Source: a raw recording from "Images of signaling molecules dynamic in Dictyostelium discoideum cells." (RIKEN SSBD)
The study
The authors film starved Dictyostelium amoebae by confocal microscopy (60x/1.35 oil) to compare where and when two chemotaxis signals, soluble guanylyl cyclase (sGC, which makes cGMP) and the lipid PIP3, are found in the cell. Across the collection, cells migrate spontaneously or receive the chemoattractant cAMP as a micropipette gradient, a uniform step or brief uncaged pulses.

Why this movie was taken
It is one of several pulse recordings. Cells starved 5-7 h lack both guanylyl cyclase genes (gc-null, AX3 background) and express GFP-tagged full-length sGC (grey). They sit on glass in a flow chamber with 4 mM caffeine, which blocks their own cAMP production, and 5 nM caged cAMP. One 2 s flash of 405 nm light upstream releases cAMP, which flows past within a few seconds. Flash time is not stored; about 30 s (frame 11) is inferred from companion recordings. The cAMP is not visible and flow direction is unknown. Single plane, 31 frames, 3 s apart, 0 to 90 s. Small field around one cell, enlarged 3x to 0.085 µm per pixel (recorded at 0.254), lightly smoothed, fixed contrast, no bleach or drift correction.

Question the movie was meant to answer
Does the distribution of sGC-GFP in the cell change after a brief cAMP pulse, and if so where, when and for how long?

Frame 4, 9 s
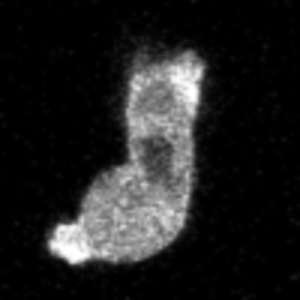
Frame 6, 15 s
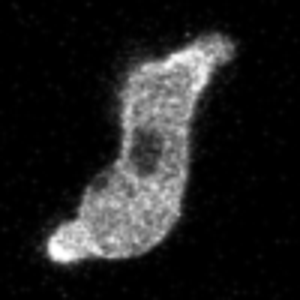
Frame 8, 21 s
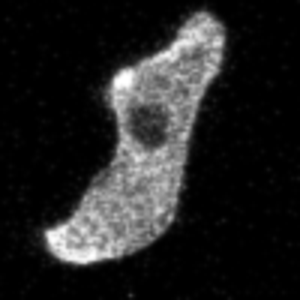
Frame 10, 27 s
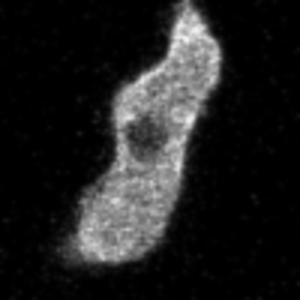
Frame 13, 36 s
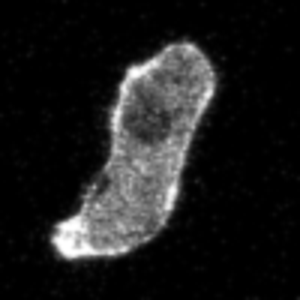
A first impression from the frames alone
SGC capture at the rear corner may be quasi-periodic, about every 12-15 s, before and after the pulse. Seen: rear enrichment is strong at about 9-12 s, 21 s, 36-39 s, 48 s (compact tip), 63-66 s, 75-78 s and 84-90 s. It is weaker at 18, 27, 42-45, 54-60, 69 and 81 s. The notes call the site recurrent but do not mention a rhythm. Known: the Dictyostelium cortex is excitable, and its actin can oscillate with periods of roughly 10-20 s. Inference: a local cortical oscillator may gate sGC binding, with the pulse enlarging or resetting one cycle instead of starting a separate event. The 36 and 48 s peaks are joined by an incomplete trough, focus changes contribute at 18 s, and seven peaks by eye are too few to prove periodicity.

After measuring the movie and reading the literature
Rear-corner sGC flares recur, but without proven rhythm
In one Dictyostelium cell the enzyme sGC brightens again and again at the rear corner, but the spacing is no more regular than random fluctuations would give, none of seven other cells shows such a rhythm, and some dim phases may be the rear tip leaving focus.

The tests that would decide the proposed mechanism could not be run: there is no actin marker, latrunculin treatment, z-stack, unstimulated control or faster recording of this cell. What follows concerns timing only.

The lower-left corner of 1 of 1 cell in the main movie repeatedly gains and loses sGC-GFP. Relative to cytosol it is high near 0, 12, 21, 36-39, 48, 63-66, 75 and 87-90 s and low between, as the first reader saw. The changes far exceed pixel noise.

The rhythm is not established. Peaks lie 9-18 s apart, mean about 12.5 s. Noise of equal persistence sampled every 3 s gives 10.2-10.5 ± about 1.6 s and is as regular in 22-23% of runs. Autocorrelation at 12-15 s is negative in every unbridged measure and power in that band is not above noise. The method finds a strong regular oscillation in 92-100% of simulations, but an irregular one in only 60%. None of 7 trackable cells in three companion movies shows the interval at the rear or at either end.

Some results lean the other way. Omitting blurred frames moves one of three measures to 13.1 s (P 0.07), and one of six blur-corrected tests gives P 0.03. Other measures disagree and stricter exclusion removes the effect. I do not count these as support, but they keep an irregular cycle open.

Imaging could contribute to the dips. Corner signal falls when the rear edge blurs, though not when other edges do, and haze appears at 18, 24-27, 54 and 81 s. This correlation is partly mechanical, and z-motion is inferred. Blur is not the whole story: simulated blur mostly fails to lower the brightest corner pixels to the observed minima, and the low at 57-60 s has a fairly sharp edge.

The 36-39 s peak accompanies a whole-rim rise and cytosolic fall, the expected shape of a global cAMP response. Enlargement or resetting of a local cycle is untested.

The simplest account is irregular sGC enrichment at a lobe that changes shape and probably height. The nearest paper opened, a review, describes the cGMP pathway as excitable, with a 10-20 s refractory period, citing the likely source, Tanabe et al. 2018, which could not be read. Others report sGC in actin-rich protrusions and pseudopods every 13.4 s, and cortical actin oscillations of 9-13 s; similar timescales are leads, not tests. What might remain new is only the rear location of repeated flares, in one cell.

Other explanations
1. Local cortical oscillator (12-15 s) enlarged or reset by the pulse. FOR: mean spacing resembles published actin oscillations (12.9 ± 3.2 s after Gβ sequestration; foci 9 ± 2 s); two leaning blur-corrected results (P 0.07, 0.03). AGAINST: negative raw autocorrelation and no excess band power, the other blur-corrected tests, 0 of 7 companion cells. Reset untestable. About 8%.
2. Focus and lobe geometry alone, constant enrichment. FOR: rear-specific blur correlation; simulated blur lowers the mean measures to many observed dips. AGAINST: sharp-edged frames (<6 px) still range 1.37-2.45 in p95, and simulated blur leaves p95 mostly above the dips. Simulated lateral blur is not true z-motion, so this is not excluded for single dips. About 7%.
3. Pseudopod-like cycle of the lobe; published pseudopod interval 13.4 ± 1.6 s. Lobe reshaping is visible, protrusion timing was not measured. About 5% as a regular cycle; irregular protrusion is part of the best explanation.
4. Bleaching, saturation, duplicate frames: saturated pixels ≤0.8%, no duplicates; bleaching cannot alternate. Rejected as cause of the alternation.

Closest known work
PMC10933043 (opened), nearest: review calling cGMP signalling an excitable system "of its own periodicity", sGC refractory period 10-20 s. Same: molecule, repeated excitation, timescale. Differs: leading edge, no rear-corner site in the passages read. Left as possibly new: only that flares return to a rear corner, in one cell.
PMC4758609 (opened): cortical actin oscillations, 12.9 ± 3.2 s after Gβ sequestration, foci about 9-10 s. Differs: actin marker, and perturbed cells for the global oscillation.
PMC7877599 (opened): sGC-GFP in F-actin-rich protrusions, lost with latrunculin A; pseudopods every 13.4 s. No rear sGC rhythm in passages read.
PMC2729408 (opened): sGC at the leading edge through its N-terminus; no rear recurrence in passages read.
PMC11988041 (opened): review, cortical sGC moves to the anterior.
PMC545927 (Veltman 2005): not in the open collection, not read. PMC11658709 (Rac1 oscillations): abstract only.

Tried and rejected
Four corner measures and a fixed box: no positive autocorrelation peak at 12-15 s in the unbridged traces; bridging the pulse gives one value of +0.10 at 12 s (excess area; P 0.11-0.31). Front box: irregular spacings of 6-18 s. Blur-excluded and blur-regressed tests: two leaning results, P 0.07 and 0.03, the rest P 0.11 or above; not counted as support because of multiple tests and disagreement between measures. First companion tracker failed and was replaced; rear assignment by net motion added (it crashed). Display gamma 0.85 was undone before measuring; smoothing and 3x enlargement remain, acting on space rather than time. Single-plane excerpting can create dips; 3 s sampling and eye-picked peaks favour spacings near 9-11 s even in noise. Ten searches did not return the source paper.

